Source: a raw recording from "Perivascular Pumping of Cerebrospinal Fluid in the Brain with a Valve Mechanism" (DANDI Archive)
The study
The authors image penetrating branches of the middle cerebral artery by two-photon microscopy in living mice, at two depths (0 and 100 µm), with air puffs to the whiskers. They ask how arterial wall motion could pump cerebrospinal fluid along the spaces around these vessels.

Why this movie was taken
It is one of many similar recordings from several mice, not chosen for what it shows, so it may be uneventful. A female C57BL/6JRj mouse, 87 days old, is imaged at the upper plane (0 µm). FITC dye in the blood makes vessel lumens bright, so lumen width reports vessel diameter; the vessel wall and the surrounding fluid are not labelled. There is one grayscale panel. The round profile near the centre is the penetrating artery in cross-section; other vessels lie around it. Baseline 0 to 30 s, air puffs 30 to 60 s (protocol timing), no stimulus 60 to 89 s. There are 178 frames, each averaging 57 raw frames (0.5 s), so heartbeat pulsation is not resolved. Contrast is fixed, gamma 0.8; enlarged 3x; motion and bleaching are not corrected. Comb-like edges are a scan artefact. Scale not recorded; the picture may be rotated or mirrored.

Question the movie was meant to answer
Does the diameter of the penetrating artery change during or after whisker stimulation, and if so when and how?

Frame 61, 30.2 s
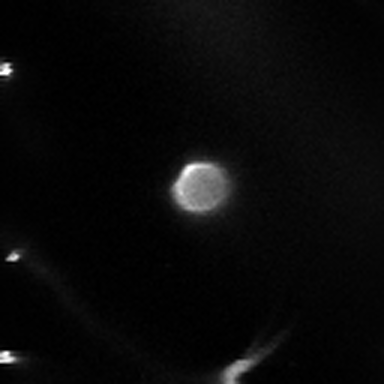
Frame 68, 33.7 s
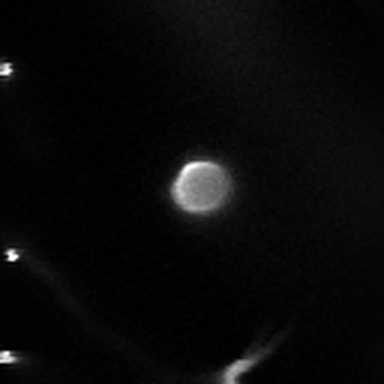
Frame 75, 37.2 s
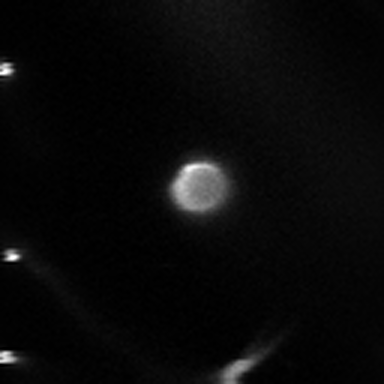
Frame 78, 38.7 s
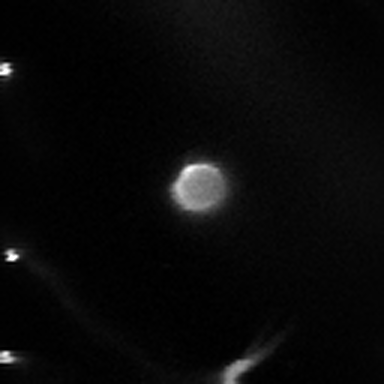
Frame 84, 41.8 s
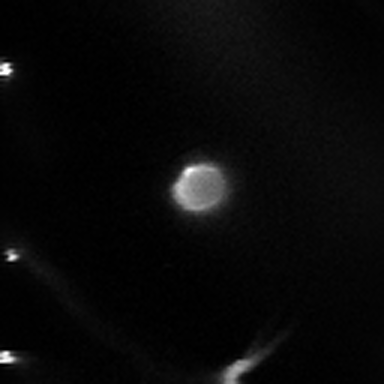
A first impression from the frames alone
The artery answers the puff period with four separate dilations about 9 s apart, not one sustained dilation. Seen: lumen width is flat to about 1% until 29 s. It then rises by roughly 9 to 11% four times (peaks near 34, 45, 54 and 62 s), falls after each, and returns fully to rest at about 42 s while puffs are scheduled. My earlier comparison found the 100 µm recording of this mouse also quiet at first, then peaking near 35, 44, 52 and 63 s. Known: 30 s of whisker puffs gives an average dilation that grows while stimulation lasts (PMC9780254), and mouse vasomotion runs near 0.1 Hz (PMC11023696). Inference: stimulation or arousal may switch a quiet artery into an oscillating state, or puffs may be grouped. The middle peaks differ by 1 to 2 s between the two recordings, which weakly favours a loosely timed drive over a rigid clock. Averages across trials would blur such waves into a plateau.

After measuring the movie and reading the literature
Brain artery swells in repeated waves during puffs
In one of five mice, a brain artery widened in four separate waves about nine seconds apart around a half-minute of scheduled whisker puffs, at two depths, while the only closely shared event, in four of five mice, was a rise soon after the puffs were due to start.

A penetrating artery is expected to widen when whiskers are stimulated and to stay wide while stimulation lasts. In mouse 313, one of five mice, it did something else. After a quiet half minute the lumen widened by 9 to 11% four times, peaking near 35, 45, 54 and 62 s. Three edge measures agree, the field barely moved, and diameter did not follow sharpness or brightness. Half-second averaging of a single plane could not create waves this slow and large. They are real lumen changes.

The description needs correcting. The artery left rest at 29.2 s, before scheduled puffs, and this rise was slightly faster than the one at 33.7 s. Only the trough near 42 s reached rest; later ones stopped near +3%. The fourth peak falls after the scheduled end.

The same mouse at 100 µm had four larger waves at nearly the same times, so the pattern holds in two of six recordings. Both carry a rhythm near 0.11 Hz beyond correlated noise; 311 shows a slower one, and 312, 314 and 315 none. What mice share is narrower: a rise at 33.2-33.7 s in four of five (P = 0.0028). In 38-58 s they do not agree, and a shared wave near 61 s is only suggested (three of five, P = 0.12). The two recordings of mouse 313 are themselves not significantly locked (r 0.60, P 0.094).

The cause is untested. No puff log, behaviour or no-puff recording is available. My preferred account, at even odds, is an onset dilation followed by loose cycling at a known arterial rhythm (PMC11023696). Rises before 30 s in 312, 313 and 314 count against a simple stimulus trigger and favour whisking, running or a wrong clock; awake mice run at stimulus onset and offset (PMC9780254). Puffs grouped differently in each session also remain possible.

This is close to print. A recent model describes dilation-constriction cycles recurring two to three times in a 30 s stimulus and cites measured stepwise traces (PMC13138759). What is left is a single-animal case at two depths with one trough reaching rest, and a caution, inferred here, that trial averages may hide waves. The source paper could not be opened, so whether it shows this is unknown. Relevance to perivascular pumping is likewise inference, since no fluid was imaged.

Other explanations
1. Puffs given in trains about 9 s apart (ordinary repeated evoked dilation), about 20%. For: similar intervals in both recordings of 313; 312 and 314 also rise at 41-43 s. Against: 314 is at a trough at 52.3 s, 312 and 311 lack a wave there, and no cross-mouse agreement in 38-58 s. Different grouping per session is not excluded; puff times are not in the record.
2. Bouts of whisking, running or arousal, about 25%. For: rises before scheduled puffs in 3 of 5 mice, which cannot be puff-evoked if the clock is right; in awake mice running occurs at stimulus onset and offset (PMC9780254). Against: no large field movement with each wave in the main movie (largest step 0.5 px), though in the 100 µm movie sub-pixel lateral shifts do accompany the waves (r 0.81). Whether mice were awake is unknown here.
3. Spontaneous vasomotion unrelated to puffs, about 4%. For: a weaker wave at 79 s; the two 313 recordings are not significantly locked. Against: quiet before, active during, twice; shared rise at 33.5 s in 4 of 5 mice.
4. Focus, motion, bleaching or frame averaging, about 1%. Against: three edge measures agree; stable field and lumen brightness.

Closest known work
PMC13138759 (opened), nearest: a model of penetrating arterioles in which dilation, delayed myogenic constriction and astrocyte-triggered re-dilation form a cycle that 'may occur two to three times during a 30 sec sustained sensory stimulation in awake mice', citing measured signals as stepwise. Same: repeated waves in a 30 s stimulus. Differs, and left as new: single-trial traces from one mouse at two depths in which one trough reaches baseline, and a fourth wave near the scheduled end.
PMC9780254 (opened): awake mice, penetrating arterioles, 30 s whisker stimulation; averaged dilation bimodal and growing; smooth-muscle calcium dips at ~2.5 s and 20-30 s; running at stimulus onset and offset. Differs: trial averages, two components.
PMC11023696 (opened): spontaneous vasomotion ~0.1 Hz, which stimulation can alter; entrainment to 0.25 Hz visual stimuli. Differs: rhythmic stimulus.
PMC12285523 (opened): anaesthetised mice, 0.06-0.2 Hz arterial oscillations attributed to neuronal activity. Differs: spontaneous, gas challenge.
PMC9941497 (opened): slow arteriole oscillations in NREM sleep and locomotion. Differs: state-driven, no puffs.
PMC12096159 (opened): spontaneous slow arteriolar oscillations in awake mice. PMC7441569 (opened): simulated hyperaemia and perivascular exchange; no such waves in the passages read.

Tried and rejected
Focus or motion as cause. Noise burst near 35 s as a stimulus mark: its time differs in every movie. Rigid shared puff clock: not supported after 38 s. Offset response: 3 of 5 mice, P 0.12, not established. Agreement between the two 313 recordings: uninformative (P 0.45; null fitted to the same six intervals). Field jitter as puff marker: no common times. A first registration script failed. The coincidence test in a check used a coarse grid that missed one mouse (3 of 5, P 0.05-0.06 for the onset); a check replaces it with windows starting at each event (4 of 5). Searches for stimulus-reset arteriole oscillation found nothing direct.

